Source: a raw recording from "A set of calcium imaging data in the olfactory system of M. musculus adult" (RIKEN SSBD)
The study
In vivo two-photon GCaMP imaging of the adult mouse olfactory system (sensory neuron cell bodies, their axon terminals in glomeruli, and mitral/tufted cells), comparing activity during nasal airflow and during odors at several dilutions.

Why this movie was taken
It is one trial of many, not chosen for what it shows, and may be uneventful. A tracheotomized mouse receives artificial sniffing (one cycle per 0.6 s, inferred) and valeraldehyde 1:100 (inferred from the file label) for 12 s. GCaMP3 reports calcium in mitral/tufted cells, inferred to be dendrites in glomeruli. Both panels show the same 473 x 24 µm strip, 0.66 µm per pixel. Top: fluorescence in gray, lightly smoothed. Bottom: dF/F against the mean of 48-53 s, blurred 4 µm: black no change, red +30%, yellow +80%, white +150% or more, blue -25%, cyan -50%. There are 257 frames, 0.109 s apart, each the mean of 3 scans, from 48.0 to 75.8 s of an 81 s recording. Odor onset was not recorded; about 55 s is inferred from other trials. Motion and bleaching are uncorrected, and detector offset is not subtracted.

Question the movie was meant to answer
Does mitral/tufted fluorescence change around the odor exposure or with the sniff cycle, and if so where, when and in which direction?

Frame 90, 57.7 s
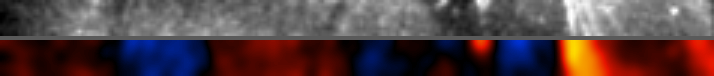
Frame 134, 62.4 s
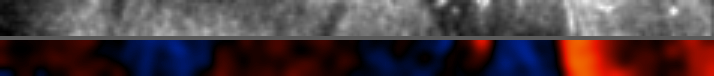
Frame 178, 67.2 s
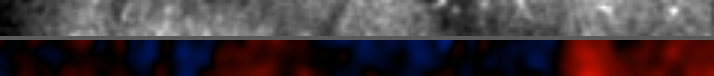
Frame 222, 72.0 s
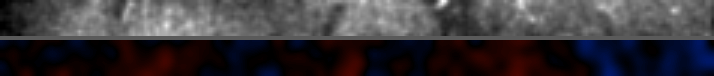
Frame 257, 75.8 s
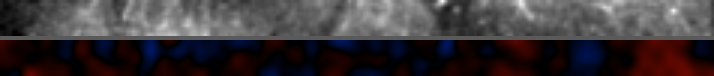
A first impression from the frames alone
Both odor-suppressed regions overshoot promptly when odor ends, then recover on different schedules. Seen: both regions sit about 5-10% below reference during odor, cross reference near 67.3 s, and average about +13% at 68-69.5 s. They then diverge. The dark-end patch declines to about +2% after 74 s, while the strip by the band still peaks near +18% at 71.0 s and averages about +6% at the end. The central glomerulus between them shows no overshoot, so a field-wide brightness or focus change is unlikely. Established: inhibition can leave rebound excitability, and an odor-off response in sensory input could look the same. Inference: each region keeps its own memory of suppression, set by local inhibition or by its own sensory input, and not by a common network state. Because the strip is still near its maximum about 4 s after odor, simple relaxation of a single conductance fits poorly.

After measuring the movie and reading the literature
Smell-silenced glomerular regions rebound when the smell stops
In one imaged strip of a mouse's olfactory bulb, two patches that dim while an aldehyde odor is present brighten above their starting level within about two seconds of odor end in four of four trials, and one of them consistently takes longer to settle than the other; the cause is untested.

What is missing comes first: no blank-air, other-dilution or input-imaging movie was offered, so cause and mechanism are untested. Every count is four trials of one odor in one strip.

In that strip, two regions of mitral/tufted dendrites dim while valeraldehyde is present and overshoot when it ends, in four of four trials. In the main movie's colour scale the dark-end patch (A) goes from -8.7% to +13.7%, and the strip by the bright band (B) from -6.6% to +12.4%. The overshoot is 2.6-6.5 times the largest pre-odor excursion in eight of eight region-trials, and starts as the excited band switches off.

Blur, frame averaging and the choice of baseline could not produce this: the gray panel shows it directly, in the same sharply bounded areas each time. Motion is small in three trials and up to 1.85 px in one. A small focus shift cannot be formally excluded without a structural channel, but is unlikely in four of four.

The second part of the finding also holds. B keeps a larger share of its overshoot than A four to eight seconds after odor, with intervals excluding zero in four of four trials. B's secondary peak near 71 s is not special: similar slow bumps occur before odor and at other times in other trials.

The interpretation is only partly supported. Different decays do not show that each region remembers its own suppression; depth did not consistently predict overshoot. The central glomerulus is not a neutral control: it too dims in three of four trials and does not rebound. Thus dimming alone is not enough for rebound, and slow drift may add a few percent.

The ripple that follows each artificial sniff falls to 0.28-0.54 of baseline in A and B during odor and then recovers, in eight of eight region-trials. Reduced excitatory drive would explain this, but so would scaling inhibition or indicator nonlinearity. After odor the ripple in B looks larger than before, but the interval excludes no change in only two of four trials, and brightness scaling accounts for much of it. I do not claim a gain change.

The phenomenon is known. Mouse mitral/tufted glomeruli show anticorrelated OFF patterns lasting seconds, with rebound after suppression named (PMC13066794). Odor-inhibited juxtaglomerular neurons rebounded in four of seven cases (PMC3578271). Suppressed calcium usually accompanies suppressed glutamate (PMC8059884). The source paper was not found. What may be new is small: a repeatable difference in decay between two rebounding regions in one field. Blank trials, a dilution series and glutamate or axon imaging would decide the cause.

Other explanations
- Release from inhibition within the bulb, with rebound (about 35%). For: neighbours D and the bright band are strongly excited, and the rebound starts as the band falls. Against: C, also beside excited tissue and dimmed in 3 of 4 trials, does not rebound; in trial 20 A and B are dimmed but A's overshoot is small.
- Flow or valve step at odor end (about 10-15%). For: blank trials absent. Against: C, with the largest sniff-locked signal before odor, does not step up.
- Focus or motion artefact (<5%). For: shifts up to 1.85 px in the off window of trial 18. Against: sharply bounded areas, the same in 4 of 4 trials including those with small shifts. No structural channel to exclude a small z-shift.
- Slow spontaneous fluctuation (<2%). Against: 2.6-6.5 times the pre-odor maximum, time-locked. It does explain the 71-s bump.
- Signal mixing from neighbours as a contributor to the A/B difference (about 15%). For: B's slow fluctuations correlate with C's, up to 0.76. Against: C and the band do not overshoot in the maps.

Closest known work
Nearest: PMC13066794 (opened in part). Two-photon GCaMP6f of mouse mitral/tufted dendrites in glomeruli, awake, 5-s odors. ON and OFF patterns are distinct and anticorrelated, glomerular activity patterns persist for several seconds, and rebound excitation after suppression is named. Same: the main finding here. Differs: other odors, awake, population vectors. Left as possibly new: paired comparison of decay in two rebounding regions, and the sniff-locked modulation through suppression and rebound; neither was seen in the passages read.

PMC3578271 (opened in part): odor-inhibited juxtaglomerular neurons, 4 of 7 rebounded above prestimulus firing; separate OFF cells. Same: rebound varying by cell. Differs: cell type, 2-s pulses.

PMC8059884 (opened in part): suppressed mitral/tufted calcium accompanied by suppressed glutamate. No rebound passage found with the words searched.

PMC5719977 (opened in part): adaptation to background odor, related only. PMC7335155 (opened, no matching passage). PMC6397952 (abstract only): mitral/tufted cells that signal concentration change, with ON- and OFF-like selectivity.

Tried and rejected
- Enlarged sniff-locked modulation in B after odor: first seen in 4 of 4 with coherent fits, then weakened by a bootstrap and brightness scaling to 2 of 4 with a clear interval. Demoted.
- 71-s secondary peak as a reproducible feature: not aligned across trials.
- Pixelwise link of suppression depth to overshoot: inconsistent sign.
- A and B fluctuating together after odor: correlations -0.33 to 0.43, no consistent sign.
- Exponential decay times: B slower in 4 of 4, but poorly constrained in trial 20 (4.6±2.0 against 15.3±8.7 s); replaced by fraction of peak left.
- Duplicate frames and saturation: none and about 0.04%.
- Positive control for the sniff measure: it finds C's modulation in every window and an increase in D during odor.
- Processing: the 4-µm blur affects only edges of regions tens of µm wide, the frame average of 3 scans barely dampens a 0.6-s cycle, and the gray panel shows the effect without the dF/F step. None could create an overshoot at odor end. The excerpt stops at 75.8 s, before B's return to baseline is complete.

